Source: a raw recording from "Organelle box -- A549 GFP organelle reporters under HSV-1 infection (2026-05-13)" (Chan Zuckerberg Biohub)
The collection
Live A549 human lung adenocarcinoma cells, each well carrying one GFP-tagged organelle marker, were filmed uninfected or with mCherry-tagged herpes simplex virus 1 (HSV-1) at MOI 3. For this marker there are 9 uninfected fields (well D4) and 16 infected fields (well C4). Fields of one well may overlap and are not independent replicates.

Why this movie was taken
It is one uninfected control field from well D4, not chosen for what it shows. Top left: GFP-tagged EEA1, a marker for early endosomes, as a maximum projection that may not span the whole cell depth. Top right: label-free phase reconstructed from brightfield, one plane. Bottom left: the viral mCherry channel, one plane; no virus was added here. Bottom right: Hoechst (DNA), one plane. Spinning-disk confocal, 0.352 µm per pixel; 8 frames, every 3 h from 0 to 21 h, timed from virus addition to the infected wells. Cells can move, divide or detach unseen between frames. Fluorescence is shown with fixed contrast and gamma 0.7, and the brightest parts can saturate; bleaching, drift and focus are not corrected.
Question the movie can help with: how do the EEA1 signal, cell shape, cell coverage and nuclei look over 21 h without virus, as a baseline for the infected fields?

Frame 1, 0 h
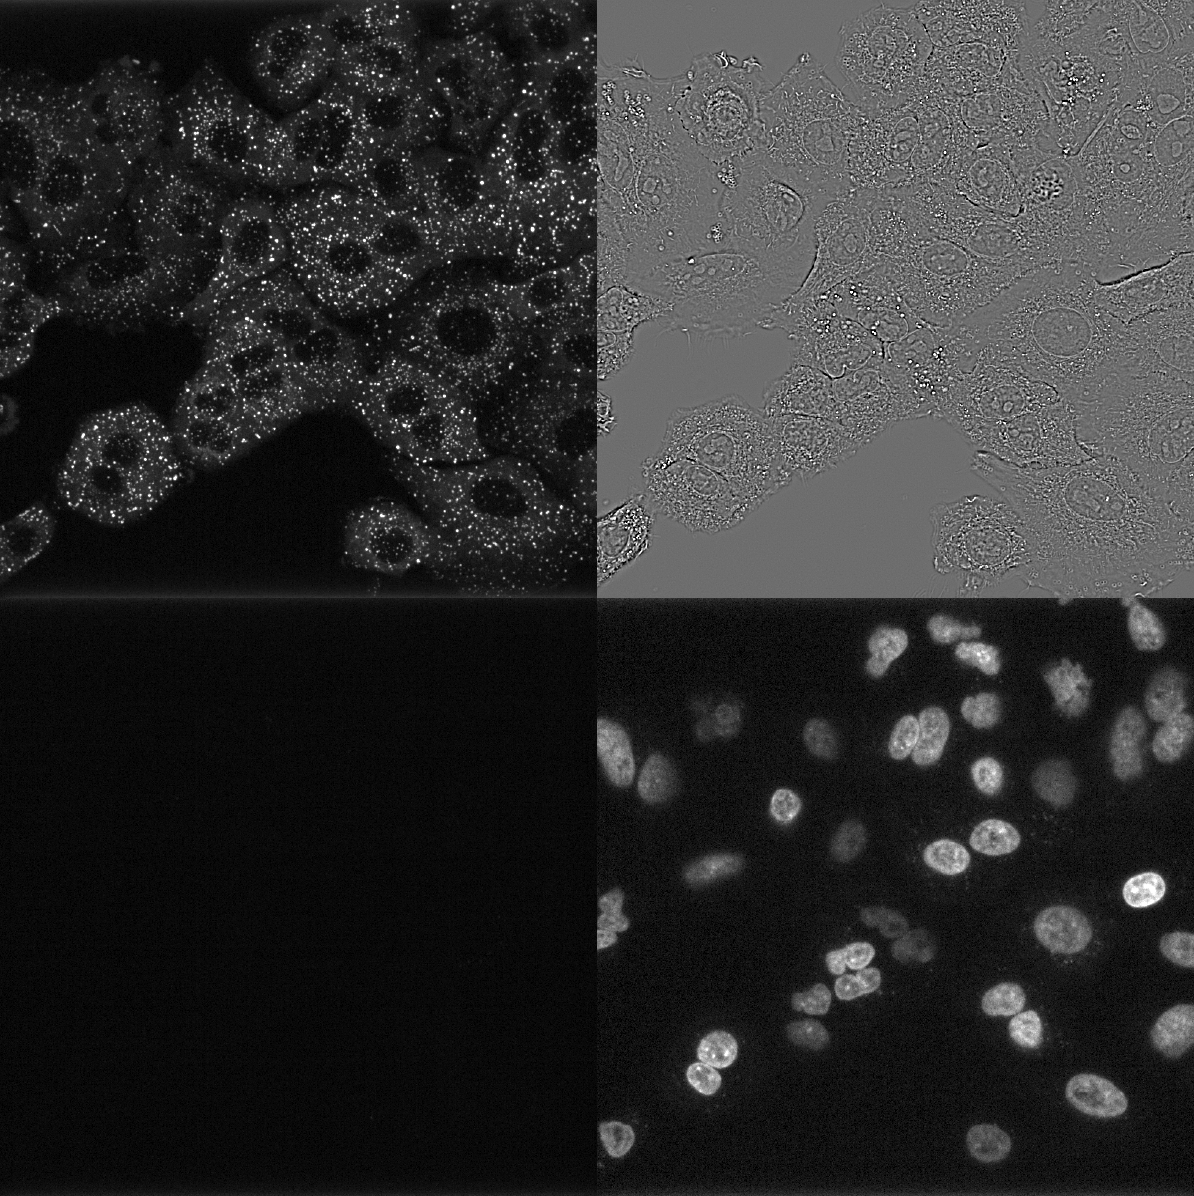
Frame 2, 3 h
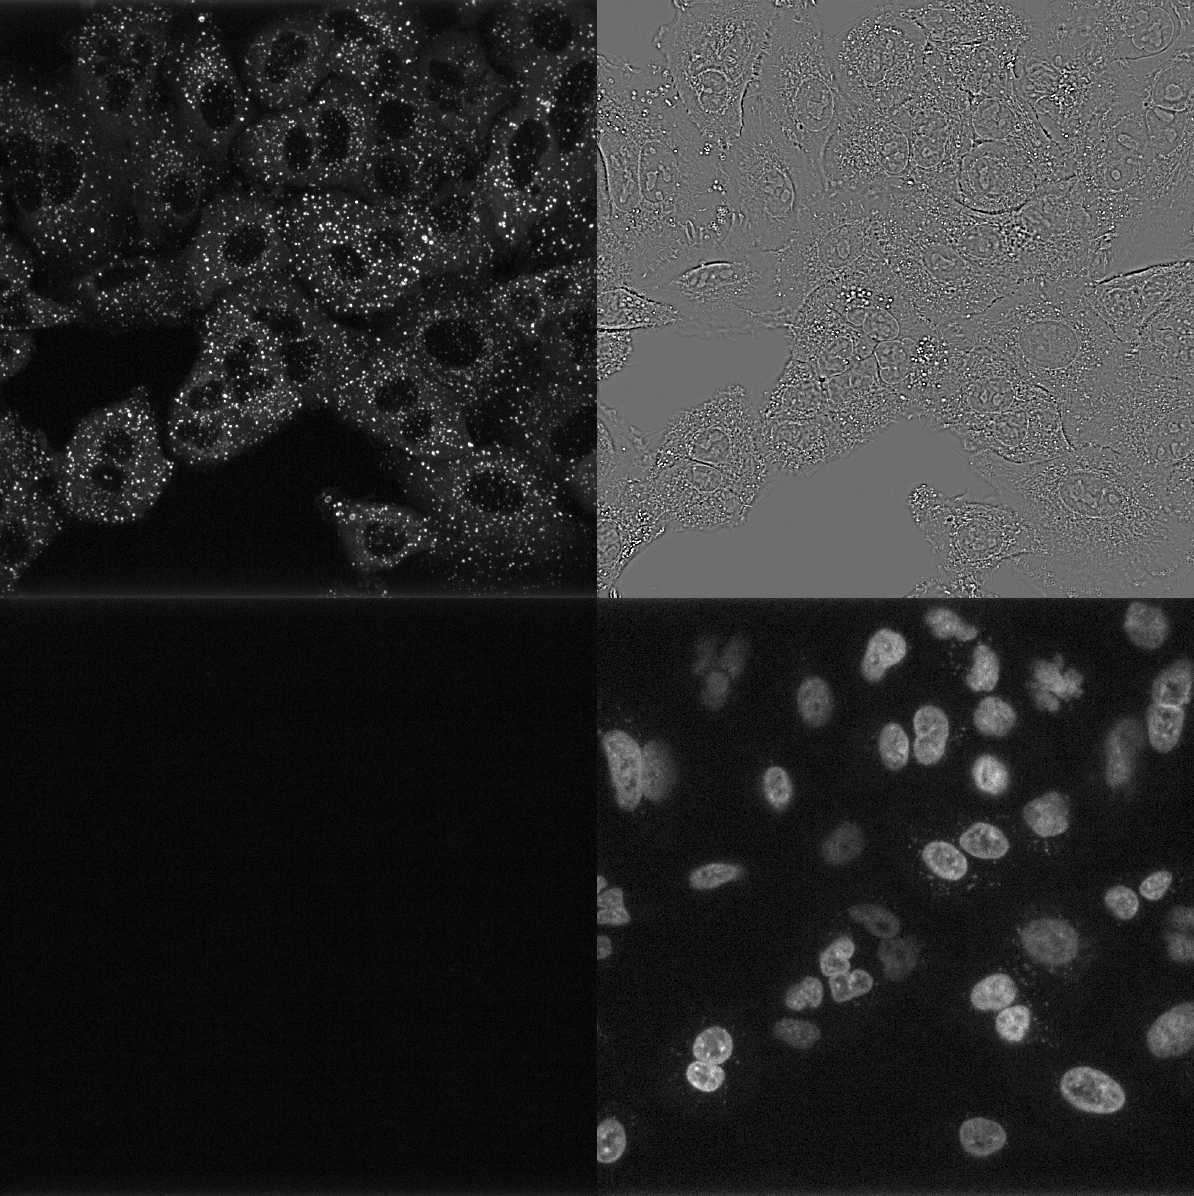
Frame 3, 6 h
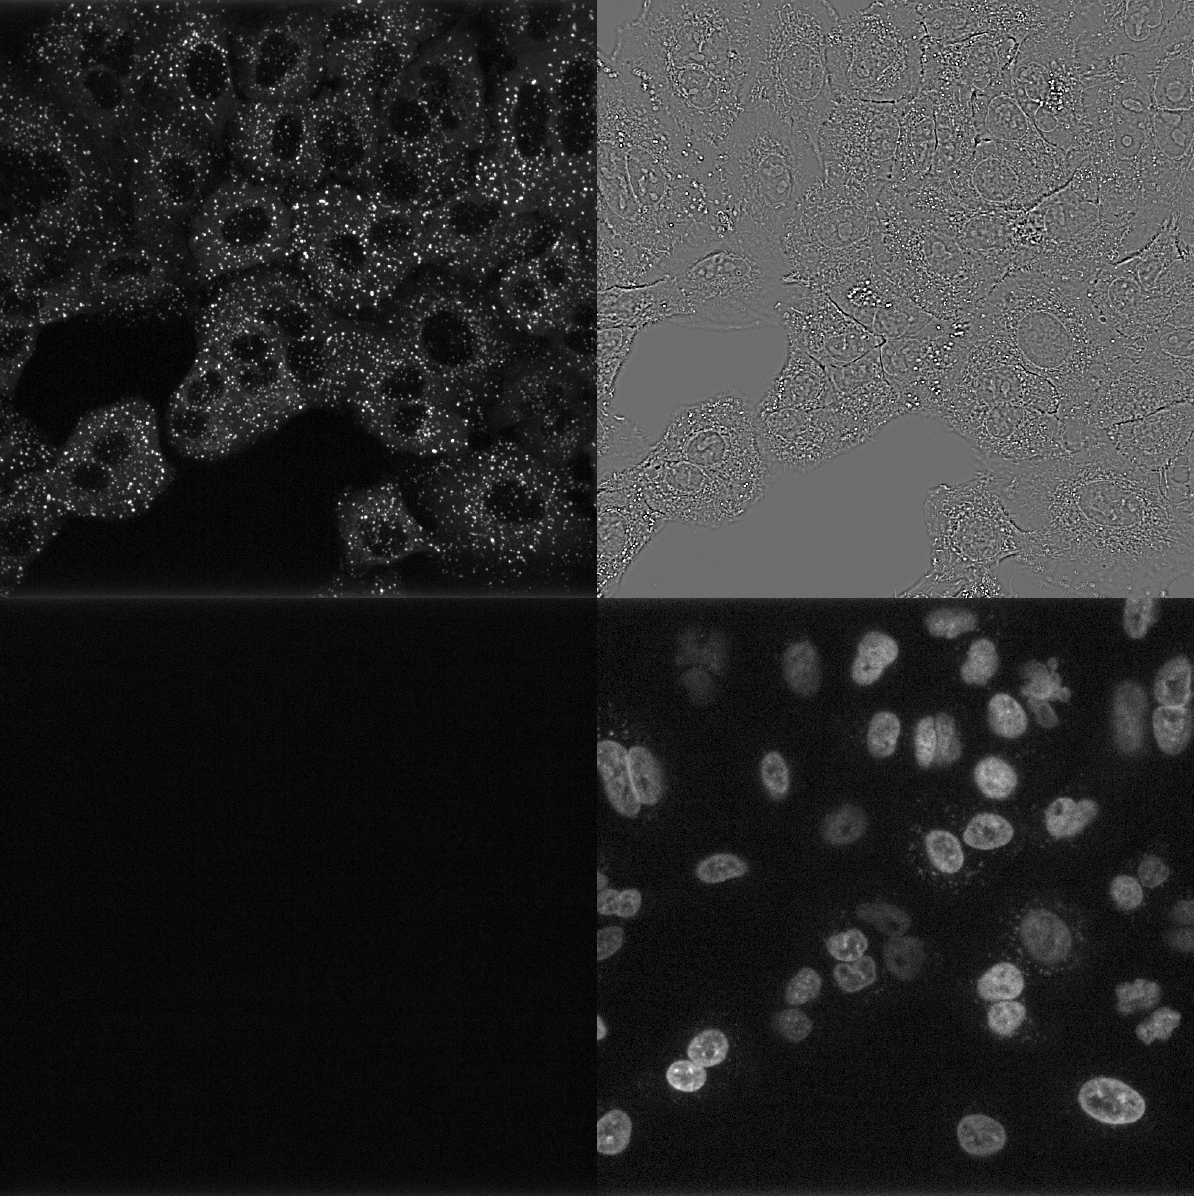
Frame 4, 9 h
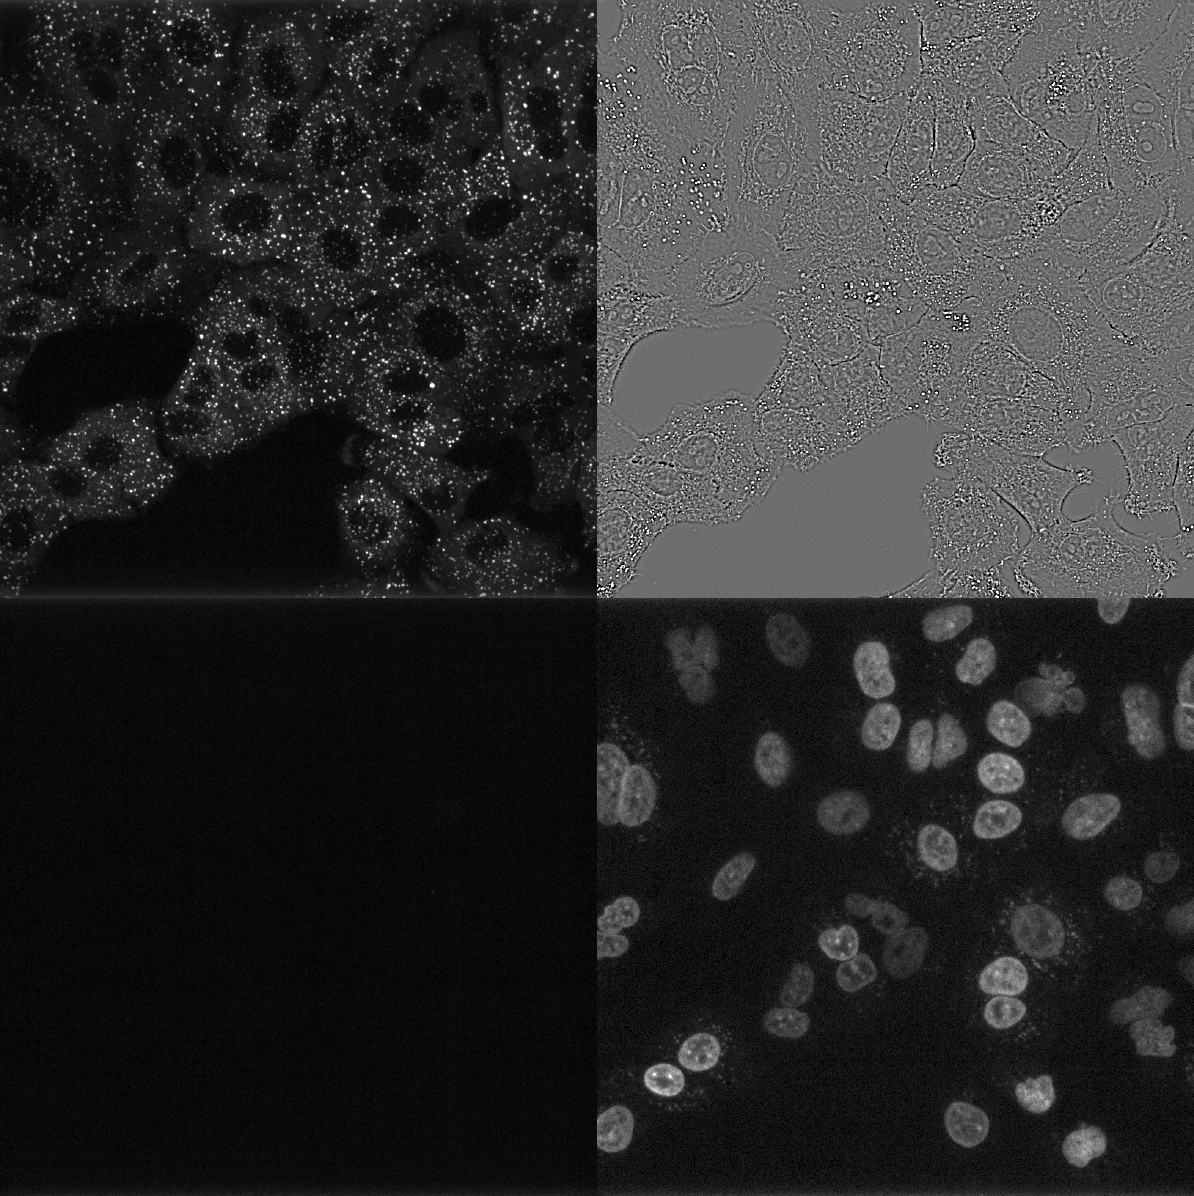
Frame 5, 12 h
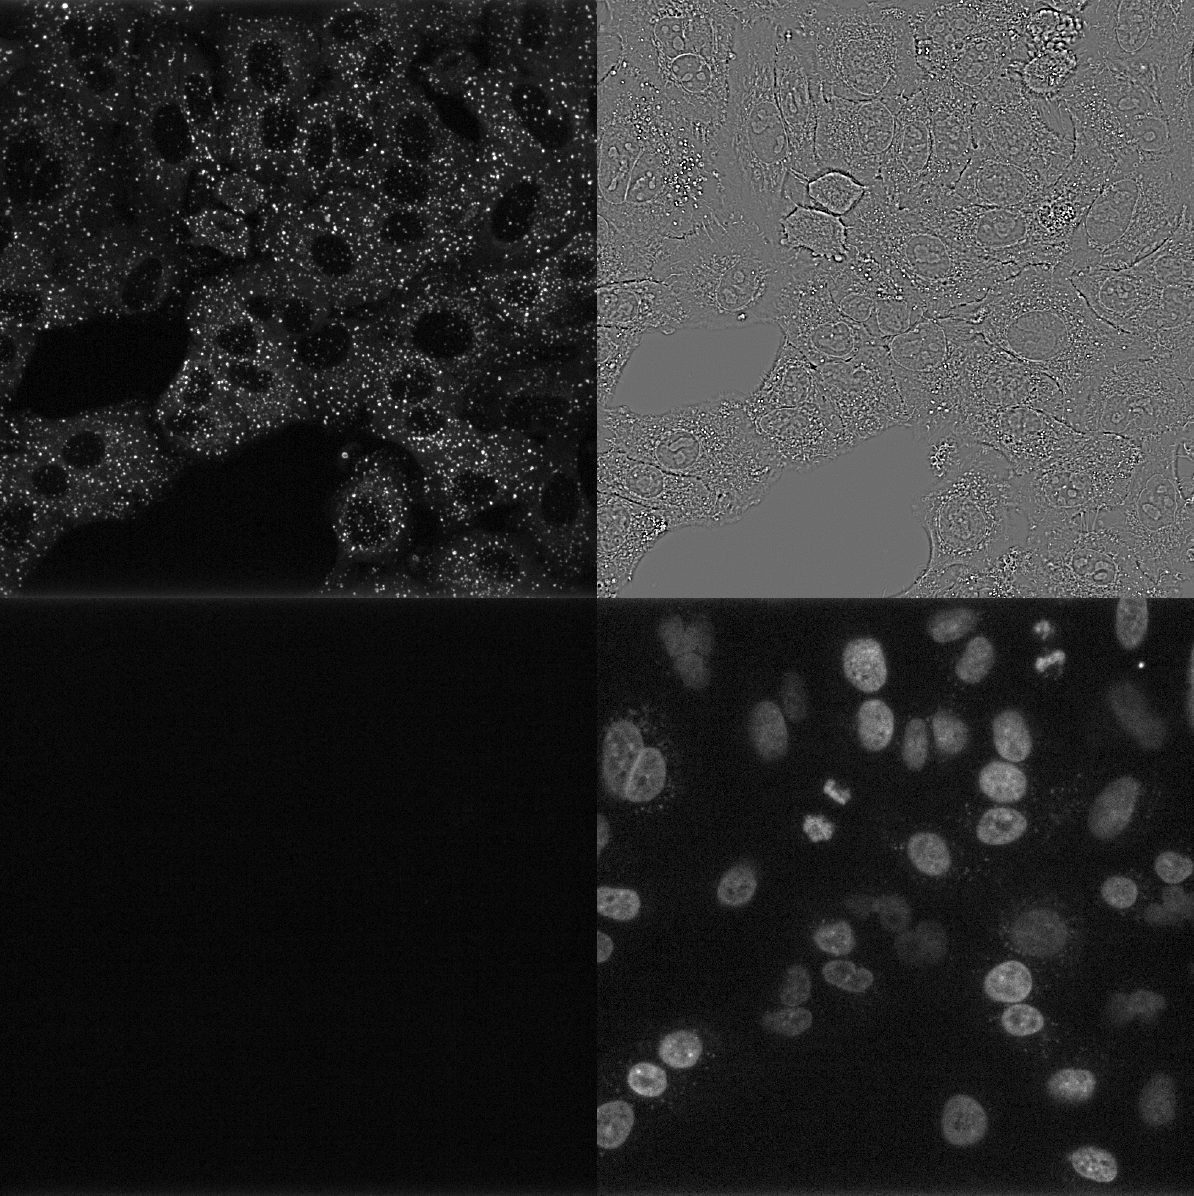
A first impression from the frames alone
Extranuclear Hoechst puncta accumulate in a subset of undivided cells while their nuclei dim. Seen: a few faint puncta beside the large nucleus at 0-3 h become a broad cloud by 15-21 h, while the nucleus inside it gets dimmer. Smaller clouds form around other cells with no visible division, and many neighbours gain almost none. Bleaching or focus loss alone should not brighten puncta while dimming the nucleus of the same cell. Known: Hoechst is a weak base that can collect in acidic organelles, and it also stains mitochondrial DNA. Inference: these cells may sequester dye in lysosomes that division does not dilute, and the large, flat, undivided cell could be senescence-like with an enlarged lysosome pool. The elongated nucleus above the small gap also stayed single without gaining puncta, so non-division is not sufficient. It matters for the infected wells because cytoplasmic Hoechst puncta could be mistaken for viral DNA.

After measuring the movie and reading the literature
DNA-dye specks collect around some uninfected cells
Over 21 hours, countable specks of DNA dye outside the nucleus increased in 7 of 25 tracked uninfected lung cancer cells, but focus changes could cause part of that, and nuclei dimmed just as much in cells without specks.

First, what could not be tested: there is no z-stack in these movies, no lysosomal, mitochondrial or senescence marker in this well, and no unstained control. Cause and compartment are inference.

Some uninfected A549 cells have Hoechst-positive specks outside the nucleus. They are not noise: 43 bright maxima against 1 equally strong dark one at 0 h, 214 against 14 at 21 h. They form a granular cloud round the large nucleus and occur in all three other control fields opened.

I tracked 25 nuclei through all frames in four fields of one well. Puncta rose in 7; in 4 of those the surrounding Hoechst total rose too; 12 stayed essentially free of puncta. The seven lie in two fields, five in the main one. The D4_0 field shows no rise per nucleus (2.5 to 2.7).

Focus matters. Around the large nucleus counts follow sharpness and collapse together at 12 h. Blurring the last frame to earlier sharpness cuts 25 puncta to 5 or none. The annular total, unchanged by this blur, still goes from 8.6 to 19.3, but it is equal at 6 and 12 h when sharpness is equal, and a 2D blur does not imitate a confocal plane leaving the granules. Nor is the annulus specific: 4 of 12 puncta-free tracks also gained. On the other side, 9 of 12 puncta-free nuclei are as sharp as the median puncta-gaining one, and puncta gain does not follow sharpness gain over 25 tracks (rho -0.10). I put true dye gain in some cells at about 60%.

The dimming nucleus is no clue: late/early signal is 0.60 with puncta and 0.60 without, so general bleaching, dye loss or focus is enough.

Remaining undivided is not sufficient, as 12 of 25 tracks with no detected division lack puncta. Two nuclei that later divided had at most two before, so dilution is not needed. Larger nuclei have more late puncta over the tracks (rho 0.45, p 0.02), but puncta density of all cells does not follow size in three of four fields. Senescence is untested.

Lysosome-related organelles are my leading guess (about 50%): the dye is a weak base and puncta lie on granular phase texture, not on EEA1. Weak fluorescence of multiply protonated Hoechst counts against it.

No paper comes with the record. The nearest paper I opened, PMC11468280, images Hoechst for days and mentions no puncta in the passages I read. The practical point is modest: such specks occur without virus, so specks alone do not show viral DNA. Infected fields are not free of them.

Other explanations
1. Focus drift alone (about 30%): for, blur test, 12 h dip and equal annulus at equal sharpness in the large cell. Against, 9 of 12 puncta-free tracks are as sharp as the median puncta-gaining one, and no correlation with sharpness gain over 25 tracks.
2. Mitochondrial nucleoids (about 15%): for, Hoechst binds mtDNA (established). Against, sharp cells show none. Untested by marker.
3. Autofluorescent lipofuscin or lamellar bodies (about 10%): for, granular and uneven. Against, fast rise. No unstained control.
4. Ingested debris or dye from dead cells (about 10%): debris-like bodies in D4_0 and infected fields; none seen beside the large cell.
5. Lack of division as the cause (about 10%): all 25 full tracks are cells with no division detected, yet 12 are puncta-free; two nuclei that later divided had at most 2 puncta before division. Against it but few dividing cells.
6. Large/senescent-like cell: mixed. Late puncta correlate with nuclear area over 25 tracks (rho 0.45, p 0.02; main 0.58, p 0.05), partly for it; but area against puncta density of all cells at 21 h is 0.32 in main and -0.15, 0.08, 0.23 elsewhere. Large rings also collect more puncta. Senescence itself untested.
7. EEA1-GFP bleed-through (under 5%): no coincidence above shifted controls.

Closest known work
Nearest opened: PMC11468280 (keyword passages), multi-day live imaging with Hoechst 33342; same, long Hoechst time-lapse; the passages I saw report no cytoplasmic puncta. What is left as new is only the count, 7 of 25 control A549 cells.
PMC7674423 (opened at keywords): Hoechst 33342 has three protonatable nitrogens and weak fluorescence when multiply protonated; bacterial transporter, no lysosomes.
PMC6199859 (opened at keywords): flat polyploid A549 cells after staurosporine, residual beta-galactosidase; no Hoechst puncta.
PMC6123973 (no keyword match), PMC3599614, PMC5962532: live Hoechst or SiR-Hoechst; no such puncta in the passages returned.
Not opened, search text only: PMC3840660 (LysoTracker in lamellar bodies), PMC6143240 and PMC4463621 (live nucleoid dyes), PMC9019175 and PMC7022710 (weak-base drugs in lysosomes).

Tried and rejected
Dimming as transfer of nuclear dye to puncta: rejected, 0.60 vs 0.60. Puncta count alone as proof of accumulation: rejected, blur reproduces the early counts. Annulus as a clean substitute: weakened, 4 of 12 puncta-free tracks also rise. Non-division as sufficient: rejected, 12 of 25. EEA1 coincidence: none above shifted controls. Noise: rejected.
Withdrawn from my first draft: that infected fields have fewer puncta; per nucleus C4_0 overlaps the controls.
Could the processing have made it? Hoechst is one plane, not a projection or average, so granules can enter or leave it; this could produce part or all of the rise in counts. Gamma, black-point clipping and reduced size blunt faint signal but cannot create cell-specific clouds. The EEA1 projection makes that comparison weak.
Limits: watershed splits or merges touching nuclei; only 25 of 143 starting nuclei gave full tracks, biased to isolated, still cells; rings can hold neighbours' puncta; tracker identities were not all checked by eye.

